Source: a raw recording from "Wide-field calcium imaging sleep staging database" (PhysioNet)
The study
A collection of GCaMP recordings from 12 mice at 16.81 Hz, in 10 s epochs that the authors scored as wake, NREM sleep, REM sleep or artefact; the title indicates it was assembled for sleep staging. This is one recording of many, not chosen for what it shows, so it may be uneventful.

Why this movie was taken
It samples mouse Ms11 for 60 s; the minute was picked to hold a change of scored state if there was one. Authors' scores: 0-10 s awake, 10-30 s NREM, 30-60 s awake. No stimulus or treatment is stated. One panel shows the whole dorsal cortex by widefield GCaMP imaging, front apparently up. Mid-grey is baseline, white +1.5%, black -1.5%; outside the brain is black. Contrast is fixed within this movie but differs between movies. There are 504 frames, each the mean of 2, about 0.12 s apart. Images are enlarged 4-fold; scale not recorded. Single cells are not resolved. The whole-brain mean appears to have been removed, so shared slow waves are hidden and regions can look opposed.

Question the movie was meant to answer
What spatial and temporal patterns of cortical calcium signal appear in each scored epoch, and do they differ between states?

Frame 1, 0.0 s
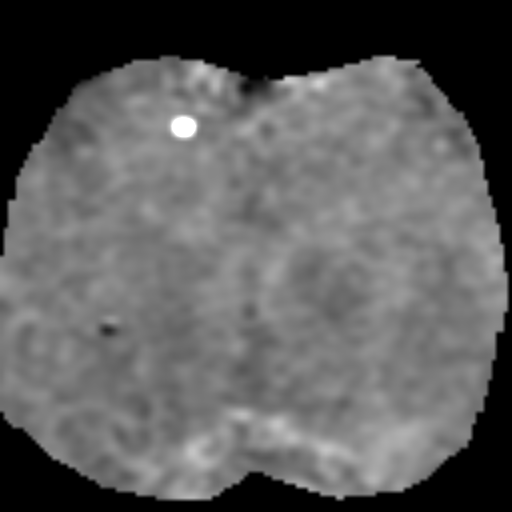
The dorsal cortex of mouse Ms11 is in an epoch the authors scored as awake, and at this instant no large region stands far from the whole-brain mean. Both hemispheres lie in view, with motor cortex toward the front, somatosensory cortex in the middle and to the sides, retrosplenial cortex along the posterior midline and visual cortex behind. GCaMP brightens when calcium enters active neurons, so each patch pools the spiking and synaptic activity of many cells and their processes, probably mostly in the upper layers.

In other work, the waking cortex shows shifting, often bilaterally matched regional activity, while in NREM thalamocortical networks alternate between firing and silence, producing slow waves. The recording should sample both states, but mean removal will hide any wave shared by the whole cortex.

Here the signal is mostly a fine, weak mottle. A parietal patch beside the midline in one hemisphere is slightly below the mean without a clear partner opposite, and the posterior midline margin is brighter, where large veins could contribute. The sharp, saturated frontal disc and the small dark posterior spot, both in the other hemisphere, are too abrupt to read as regional activity. One frame cannot establish wakefulness; that rests on the scoring.

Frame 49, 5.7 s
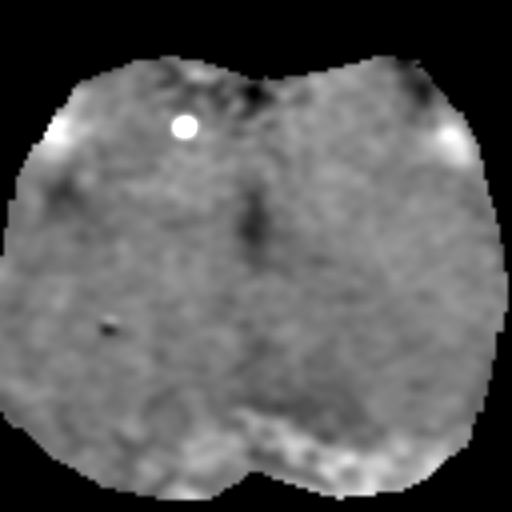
The frontolateral cortex of both hemispheres becomes active late in this interval, one side just before the other. After about five seconds with little regional contrast, a compact patch at one anterolateral margin brightens at 5.2 s, its partner follows at 5.5 s, and both reach at least +1.5% relative to the brain mean by 5.7 s. Their near-mirror positions suggest a shared drive, through callosal connections or common thalamic input, and the lag of about a quarter second does not exclude either.

In mouse maps, primary tongue-jaw motor cortex is placed about 2 mm anterior and 2 mm lateral to bregma (PMC8285666). These patches lie at or beyond its lateral edge, so a brief orofacial movement such as licking or chewing is a plausible cause; no behaviour is recorded here.

The animal probably also moves. The posterior margin behind the hemisphere that leads dips below the mean at 5.2 s and swings to about +1% by 5.6 s, which is faster than local activity usually allows, so tissue movement at the mask edge could add to the frontolateral signal.

The frontal midline falls below the mean just afterwards. That could be lower medial frontal activity, blood absorption over the sagittal sinus, or partly mean subtraction. The earlier one-sided parietal dip did not persist, so it was probably ordinary fluctuation.

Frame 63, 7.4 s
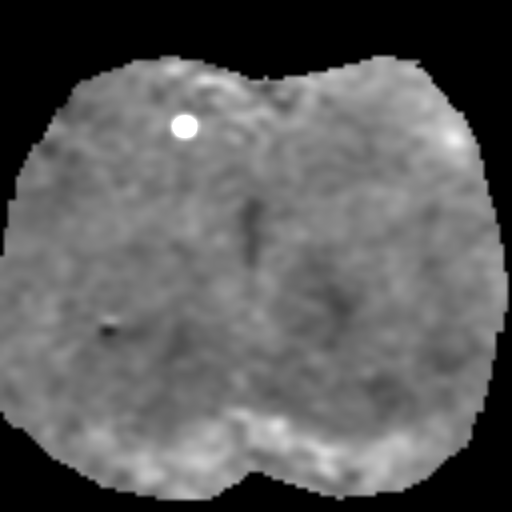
The two frontolateral cortices stop acting as a pair: one falls silent after just under two seconds while its partner stays active. Both patches stay high until 6.8 s, with a partial dip at 6.2 s that is deeper in one hemisphere. That side then drops from above +1% to below the mean by 7.4 s, whereas the partner is still about +0.8% across the patch. Spiking was therefore probably sustained or renewed in bursts, since a single brief volley would usually leave a simple decay. A short bout of mouth or jaw movement would fit the shared part, but it does not by itself explain the one-sided persistence. The frontal and posterior margins also fluctuate, so head or tissue motion could contribute.

The medial frontal dip deepens to 6.4 s and fades only partly as one patch declines. This loose coupling suggests it is not just a fixed vessel shadow, though blood volume could still play a part.

Parietal cortex on both sides drifts slightly below the mean by 7.2–7.4 s, more clearly in one hemisphere. Mean removal leaves it unclear whether neurons there became quieter or the rest of the cortex became more active.

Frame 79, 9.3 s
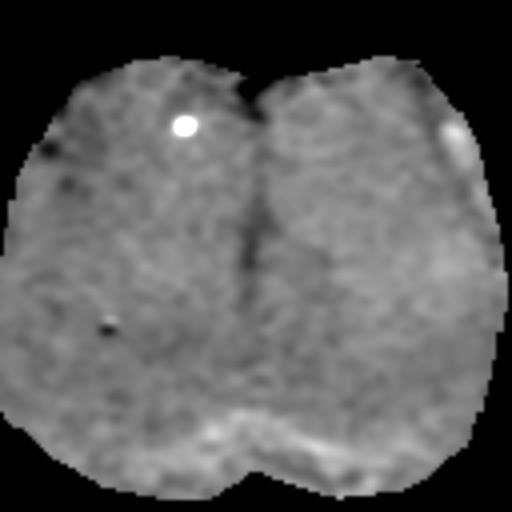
One frontolateral site stays active for a further two seconds while its partner remains silent. The active side holds near +0.7% to 9.0 s, then falls to about +0.4% by 9.3 s, so its elevation has lasted about four seconds; the other side sinks to about -0.7%. A one-sided sensorimotor bout is possible, for instance a lateralised jaw or face movement. Opposite signs at the two edges, with a dark band beside the bright one by 9.3 s, could also come from a sideways tissue displacement that persisted after the earlier movement.

The midline change is better explained by blood or slight brain movement than by local neuronal silencing. The dark strip lengthens from a short frontal segment at 7.4 s to most of the midline by 8.3–9.3 s, while the frontal notch falls to the lower limit. This narrow course, with a short side spur at 9.3 s, fits the sagittal sinus and a joining vein absorbing more light, which favours a vascular or motion origin for the medial frontal dip as well.

The parietal dips deepen to about 7.6 s and largely fade by 8.3 s. Somatosensory cortex in one hemisphere then rises slightly above the mean, perhaps from modest local activity. Nothing here clearly announces the NREM epoch scored from 10 s.

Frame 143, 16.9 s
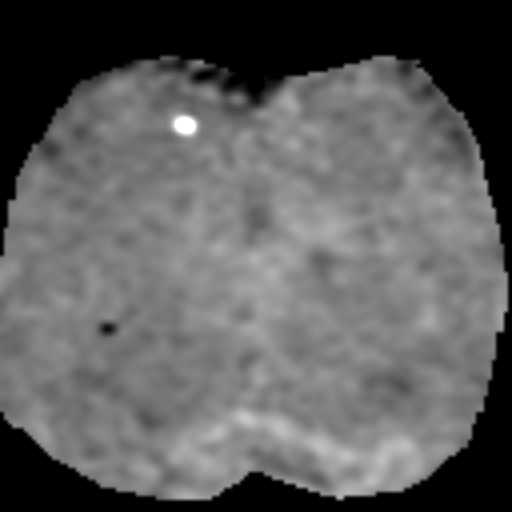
The cortex passes into the epoch scored as NREM without an abrupt regional change. Contrast stays weak, and any slow wave shared across the cortex would have been removed with the mean, so this neither confirms nor contradicts the scoring.

The one-sided frontolateral activity ends by 10.6 s. Both anterior margins brighten at 11.8 s, but by 13.1 s both lateral margins are slightly below the mean, consistent with the earlier bout being over.

Parietal cortex dips on both sides at 13.1 s, then mainly in one hemisphere at 15.6 s, leaving only a small remnant at 16.9 s. Medial parietal and retrosplenial cortex lies slightly above the mean from 14.4 s. Locally staggered active and silent periods could produce this, but such faint differences could also be ordinary fluctuation.

The midline strip largely fades between 11.8 and 14.4 s, as the posterior spot loses its bright rim, favouring a small tissue shift. A frontal segment returns at 15.6 s without that rim, so blood volume may also contribute.

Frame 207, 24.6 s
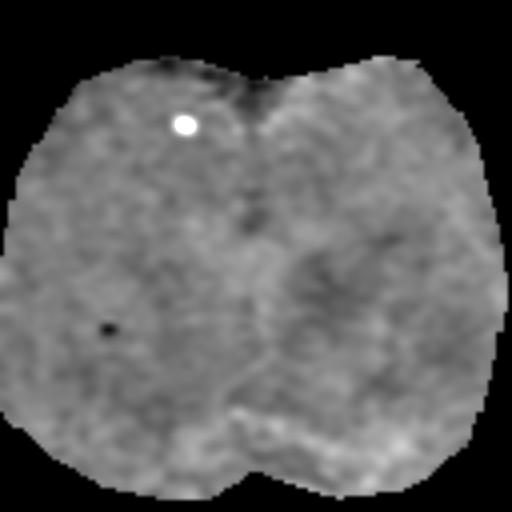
During the scored NREM epoch, the frontolateral cortex of both hemispheres becomes briefly active together, as it did in scored wake. The posterior margin behind one hemisphere turns saturated dark at 19.4 s for a single frame and is bright again 0.1 s later, while the frontal notch swings the other way. The frontolateral patch on that side brightens from 19.4 s, its partner from 19.7 s, and both are gone by 20.2 s. The posterior flash is too fast for neuronal silencing and suggests a brief brain shift, perhaps from a twitch. The frontolateral rise outlasts it by half a second, so an orofacial volley linked to that movement is plausible, though edge motion could contribute. Head-fixed mice switch rapidly between sleep and wake (PMC7758068), so a short arousal inside this 10 s block is also possible.

Parietal and neighbouring posterior cortex repeatedly falls slightly below the whole-brain mean, while a medial parietal and retrosplenial strip stays relatively high. The dip spans both hemispheres at 18.3 s, is nearly absent at 19.4 s, returns at 20.8 s, weakens by 23.3 s and is mainly a one-sided parietal patch at 24.6 s. Local networks there may be pausing, but mean removal leaves the direction uncertain. Similar dips occurred during scored wake, so they do not mark NREM.

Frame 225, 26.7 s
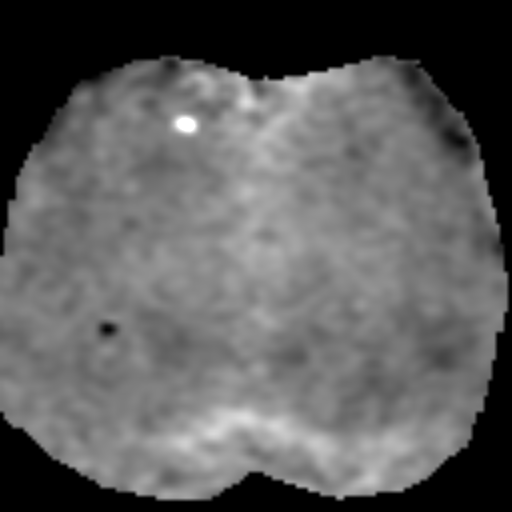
The parietal dip weakens without spreading, but lateral cortex in one hemisphere stays below the whole-brain mean. At 24.9–25.3 s posterior cortex is slightly low on both sides while the medial parietal strip is relatively high; both contrasts fade by about 26.0 s, when a lateral patch is still about 0.2% low, and posterior cortex is faintly low again by 26.7 s. The parietal networks may simply have returned to the cortex-wide level, since no front of activity crosses neighbouring areas.

The midline changes faster. The frontal notch and narrow strip stay dark through 26.4 s, then become brighter than the mean by 26.7 s, along with a broader band of adjacent medial frontal cortex. Blood volume usually changes over a second or more, so movement of the sinus, or a burst of medial frontal activity, fits this speed better. Unlike at 19.4 s, the posterior margin stays bright, so a simple front-to-back shift is less convincing.

One frontolateral margin falls in steps, darkening to 25.9 s, returning almost to the mean at 26.1 s, then dropping to about -0.8% by 26.6 s, while its partner stays low with little change. Edge movement explains such reversals more easily than local silencing; none of this identifies NREM.

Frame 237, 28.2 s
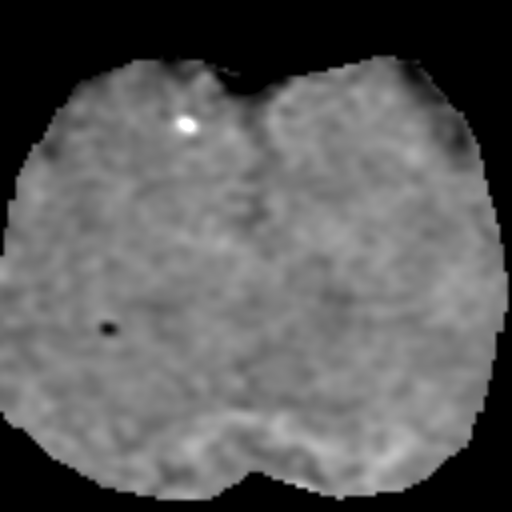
The frontal midline alternates too quickly for a simple change in blood volume, so small movements of the sinus, perhaps with breathing, look the likeliest cause. The medial frontal brightening holds through 27.0 s. A dark strip replaces it by 27.4 s, largely fades at 27.7 s, then returns by 28.2 s with the notch at the lower limit. A medial frontal burst could still have contributed to the broader brightening, but not readily to the narrow strip.

Away from the midline, posterior cortex is faintly low on both sides at 26.7–27.0 s, with a lateral patch in one hemisphere. The low area fades unevenly and is nearly gone by 28.2 s. Somatosensory cortex in one hemisphere flickers slightly above the mean between 27.3 and 27.9 s, then subsides. Brief local firing is possible, but the change barely exceeds the mottle.

Both frontolateral margins stay below the mean throughout. Nothing here identifies NREM or foreshadows the wake epoch scored from 30 s.

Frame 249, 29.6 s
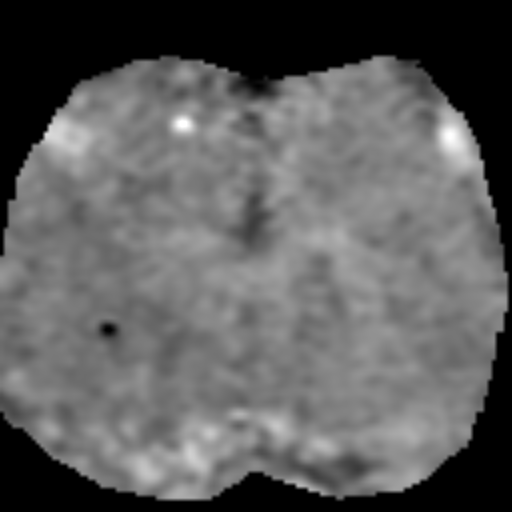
The frontolateral cortex of both hemispheres becomes active again just before the scored wake epoch, in the same order as before. At 29.0 s the posterior margin behind one hemisphere flashes dark for a single frame and rebounds bright by 29.1 s. The frontolateral site on that side turns from dark to bright at 29.2 s, its partner follows by 29.5 s, and both are clear at 29.6 s. The same posterior flash preceded the paired event at 19.4 s within scored NREM, and a smaller posterior swing accompanied the onset at 5.2 s. A stereotyped movement, such as a twitch or jaw movement, that both displaces the brain and drives orofacial sensorimotor cortex would explain the sequence.

Arousal could be beginning, since state was scored in 10 s blocks, but sleeping mice also twitch, and the event at 19.4 s was not followed by a scored awakening.

The swing from dark to bright in about a quarter second is fast, though GCaMP can rise that quickly. The frontal disc shifts slightly, so the brain probably moved, but a simple sideways shift would not easily brighten both edges one after the other.

The midline darkens within 0.2 s of the flash, concentrating in a short segment, probably the sinus again. Medial cortex rises only faintly at 28.8–29.0 s, and no wave spreads from the lateral patches.

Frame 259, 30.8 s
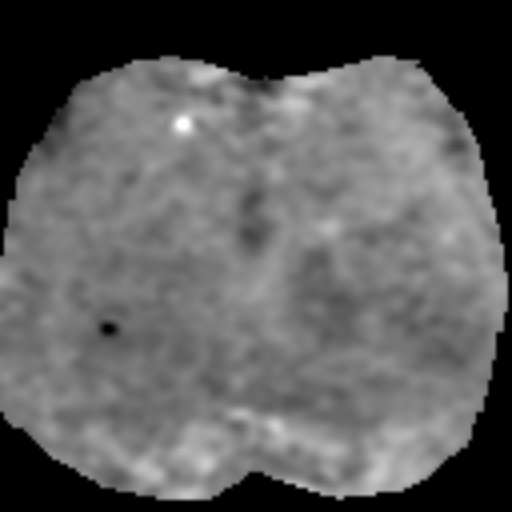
The paired frontolateral activity ends almost as soon as it began, as the cortex enters the epoch scored as awake. The side that led is faint by 29.8 s and gone by 29.9 s; its partner peaks at 29.7 s, shrinks toward the margin and is almost gone by 30.2 s. By 30.8 s the later site is well below the mean and the earlier one is close to it. Each side was active for little more than half a second, against about two and four seconds in the first bout, so this looks more like a single twitch-like volley. However, the first patch vanishes in about 0.2 s, which is fast for calcium clearance and GCaMP decay, and the dark area behind that hemisphere clears at the same time, so brain movement probably contributed.

Parietal cortex then falls below the mean, visible in one hemisphere at 30.4 s and on both sides by 30.8 s, while lateral cortex ahead of it is slightly high. Local quieting is possible, but similar dips occurred in both scored states. The short midline segment stays dark throughout, more like a steady vascular effect than the earlier flicker. No cortex-wide pattern marks the scored awakening.

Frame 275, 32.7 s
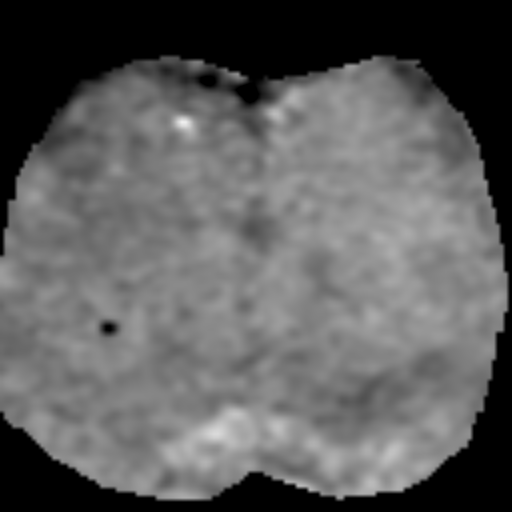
Parietal cortex in one hemisphere stays below the whole-brain mean, and over about two seconds the low area contracts toward posterolateral, probably visual, cortex. It reaches from parietal into lateral cortex at 31.1 s, retreats by 31.7 s and is a faint posterior band by 32.7 s, while the opposite hemisphere shows only a weak medial counterpart. Parietal networks may have regained activity before their posterior neighbours; a slow fall in blood absorption could look similar, and a thin, curved, vein-like line crosses the area at 31.7 s. The medial parietal strip is relatively high until about 32.1 s, then merges with its surroundings.

The frontal edge darkens more abruptly. The notch saturates from 31.7 s and spreads by 32.1–32.3 s, one frontolateral margin drops briefly at 32.1 s, and the frontal disc changes shape, so brain movement, plausibly with waking behaviour, explains this better than neuronal silencing. Frontal and somatosensory cortex in one hemisphere ends slightly higher and more uniform, too faint to mark waking.

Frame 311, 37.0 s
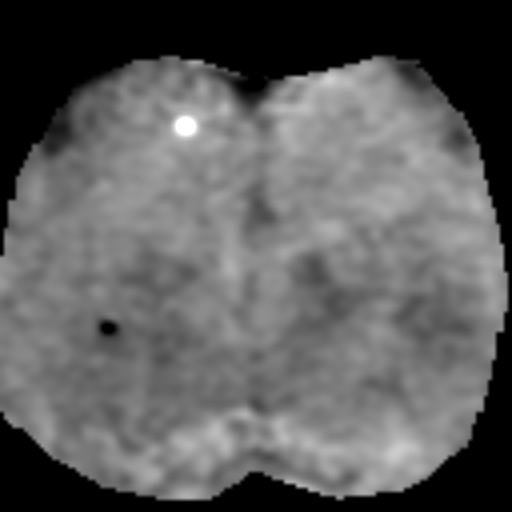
Parietal and posterior cortex dips below the whole-brain mean twice in the scored wake epoch, with a quieter spell between. At 33.4 s a compact visual-cortex focus and a parietal patch darken in the same hemisphere. By 34.1 s the other hemisphere also has a low parietal-posterior area, while somatosensory cortex beside the first parietal patch is slightly high. The parietal return shows that the contraction seen to 32.7 s was not an orderly recovery.

These contrasts largely fade from 34.8 to 36.3 s. By 37.0 s both parietal areas are low again, with a further lateral patch in one hemisphere, while frontal and anterior somatosensory cortex and a thin medial parietal strip are relatively high. Sensorimotor networks may be more active during waking behaviour, or parietal networks quieter; mean removal cannot separate these. Similar dips occurred during scored NREM, so this is no wake signature.

In the quiet spell the mouse probably moves. The posterior margin behind one hemisphere darkens for a single frame at 35.3 s, the midline then darkens, and one frontolateral site jumps from about -0.9% to +0.4% by 35.8 s and is gone by 36.1 s. Its partner barely rises, so this is a weak, one-sided version of the earlier paired events.

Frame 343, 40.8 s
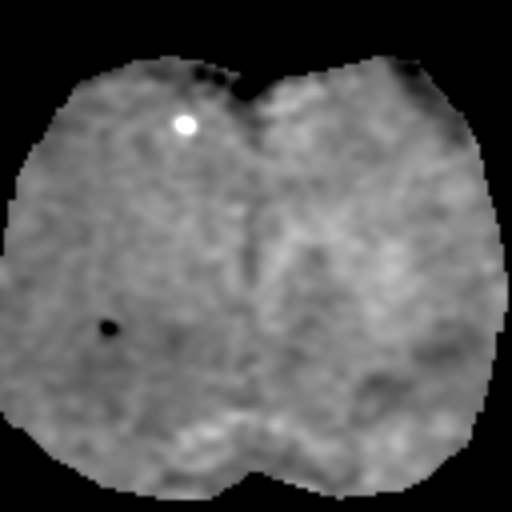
Somatosensory cortex in one hemisphere becomes modestly more active than the whole-brain mean, or falls less than the rest does, while the low areas move from parietal toward posterior cortex. The paired parietal and lateral dips weaken through 37.6 s and nearly disappear by 38.3 s. A posterolateral, probably visual, focus then darkens in one hemisphere from 38.9 s, and posterior cortex opposite is low at 39.5–40.2 s. At 40.8 s, brighter somatosensory and medial parietal tissue surrounds a small, weak parietal remnant, with two low patches farther back. The rise was fainter and patchy from 38.3 s, so its build-up was uneven. Sensory input from limb or body movement could drive it, but its weak, one-sided form leaves ordinary fluctuation possible.

The frontolateral margins diverge: one returns toward the mean by 40.8 s while the other stays dark. With saturated spots appearing along the frontal edge from 38.9 s and a lengthening, then shortening midline strip, vessel or brain movement remains the likelier cause. Paired bursts still do not recur.

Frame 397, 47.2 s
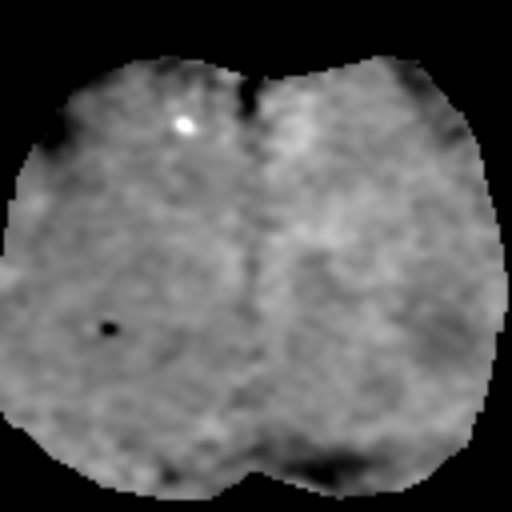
Somatosensory cortex in one hemisphere climbs a little further above the brain mean, peaking near 0.47% at 42.0 s, then loses its lead by 44.0 s, so the whole rise was a transient of about three seconds. By 44.0–45.1 s a parietal area beside it and a lateral patch are low, while a narrow band from medial parietal into anterior somatosensory cortex stays high through 46.2 s. Activity may have shifted between neighbouring sensory networks, but mean removal and slow blood changes leave this open. Posterior, probably visual, cortex is low on both sides to about 45.1 s, then recovers toward the mean; the lateral patch persists.

The mouse probably makes a brief movement at 43.9 s. The posterior margin behind one hemisphere darkens for a single frame, and the frontolateral cortex then brightens on both sides from 44.1 to 44.4 s, first and more weakly on that same side, while the midline darkens. This repeats the sequence of 19.4 and 29.0 s at lower strength, so a small orofacial volley with movement fits again.

At 47.2 s the posterior margin turns saturated dark once more and the opposite frontolateral margin darkens. Brain movement is likelier than silencing, and because such flashes occur in both scored states they do not distinguish them.

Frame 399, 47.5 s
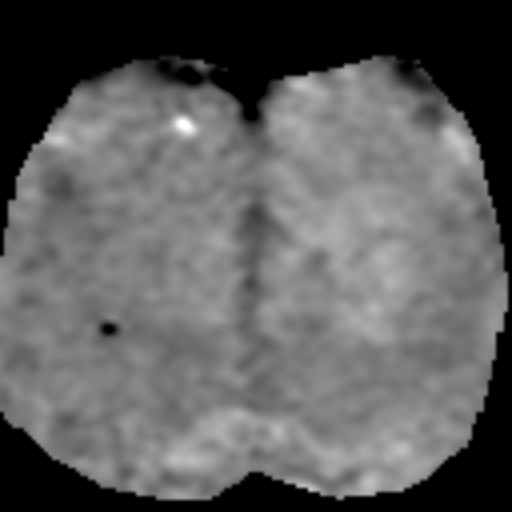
The brain most likely swings back from the movement suspected at 47.2 s, and the frontolateral cortex starts to respond. By 47.4 s the dark posterior margin has become brighter than the mean on both sides, while the frontal notch and neighbouring frontal edge saturate dark. Opposite changes at the front and back within about 0.15 s fit tissue displacement, perhaps from a twitch or posture change during scored wake, and are too fast for calcium clearance to explain the frontal drop.

The frontolateral margins also brighten, first by 47.4 s on the side of the posterior flash and then by 47.5 s in its formerly dark partner, but only as small patches beside darker tissue. A brief orofacial sensorimotor volley is possible. The same order, posterior flash and then one side before the other, was seen at 19.4, 29.0 and 43.9 s, so movement is probably part of each event and may be what drives or accompanies the volley.

The midline strip darkens, probably through sinus displacement or blood absorption. Away from the edges, the lateral low patch weakens and somatosensory cortex in that hemisphere stays only slightly high, so no regional wave accompanies the movement.

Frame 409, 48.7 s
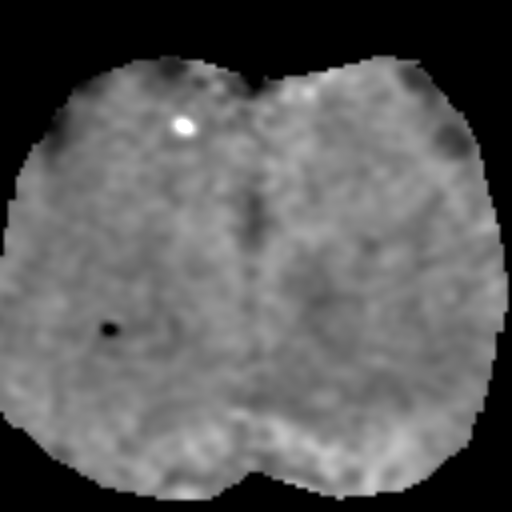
The paired frontolateral burst that followed the movement peaks and ends, brief and lopsided. The small patches seen at 47.5 s strengthen by 47.7 s: one saturates and spreads inward, while its partner stays weaker. Both shrink by 47.8 s and are gone by 48.1 s. The posterior margin stays bright throughout, so the edge swing of 47.2–47.4 s does not explain this peak well, and a short orofacial sensorimotor volley becomes more plausible. The side that lags here is the stronger one, so the lead does not simply reflect a larger signal. Some movement probably still contributes.

Both sites then darken from 48.1 to 48.7 s, which brings them back toward the low level they held before the burst. That needs no extra inflow of blood to explain it, although a slow vascular effect may underlie the low level itself.

Somatosensory cortex in the hemisphere with the weaker patch stays slightly high to about 47.8 s, then returns toward the mean, and a faint parietal dip appears beside the midline by 48.7 s. The frontal notch and midline strip meanwhile recede unevenly, as expected if the brain or sinus is settling.

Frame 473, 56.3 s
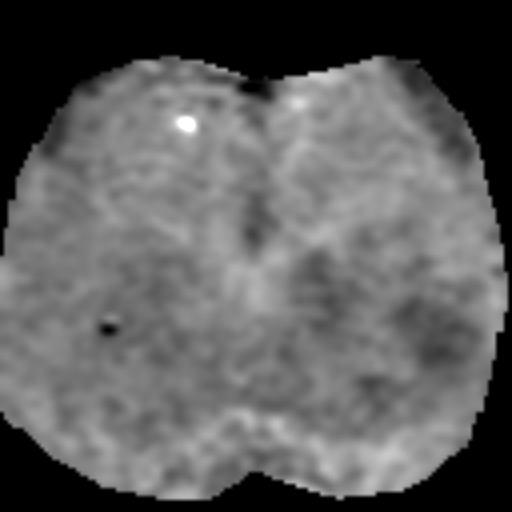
Parietal and posterolateral cortex again falls below the whole-brain mean late in this scored wake stretch, after several seconds in which the low area lay farther back. The earlier parietal dip largely fades by 51.2 s. Posterolateral, probably visual, cortex in one hemisphere then forms an elongated low arc at 52.5 s that becomes diffuse by 55.0 s, while medial parietal and neighbouring somatosensory cortex is slightly high.

By 56.3 s both parietal areas are low, more strongly in the hemisphere that held the arc, which also has a distinct lateral patch at about -0.45%. A thin medial parietal band stays high and continues into anterior somatosensory cortex. This arrangement resembles those at 37.0 and 44–45 s. The two parietal areas rise and fall together, so they probably fluctuate as a linked bilateral network, though blood absorption could contribute and mean removal leaves the direction unclear.

Both frontolateral margins are dark for most of the interval, with one short interruption: at 50.5–50.8 s one site jumps from about -1.2% to just above the mean and falls back, while its partner rises only slightly. No posterior flash precedes it, so a small one-sided volley or local edge movement is possible. The low level around it is sustained, which fits slow drift or vascular change better than a response to one burst.

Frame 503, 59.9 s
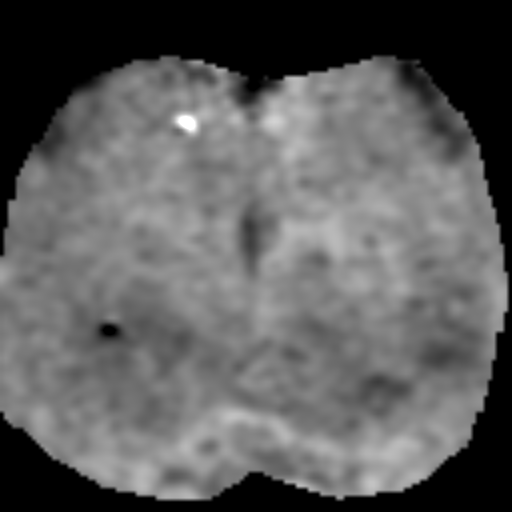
Frontal and lateral somatosensory cortex in one hemisphere rises modestly above the whole-brain mean for about a second. The rise is clearest at 57.5–58.1 s, ending as a lateral somatosensory band that fades by 58.7 s. A short sensorimotor episode during scored wake is plausible, but the midline strip lengthens and the posterior midline arc breaks up at 57.5 s, so blood or brain movement may contribute.

The paired parietal dips weaken meanwhile. Low areas re-form from 58.7 s farther back, on both sides by 59.3 s, with two lateral and posterolateral patches in the more active hemisphere. Medial parietal and somatosensory tissue in front of them is slightly high, so this recurring contrast moves rather than staying fixed.

The frontolateral margins lift together twice, at 56.7–57.0 s and more weakly at 58.8–59.1 s, but only from their low level to about the brain mean. These look like faint versions of the paired events, without the posterior flash, just before and just after the somatosensory rise.

Across the minute, parietal-posterior dips, paired frontolateral bursts and edge flashes each appeared in both scored states. With shared waves removed, the recording reveals no reliable wake–NREM difference.

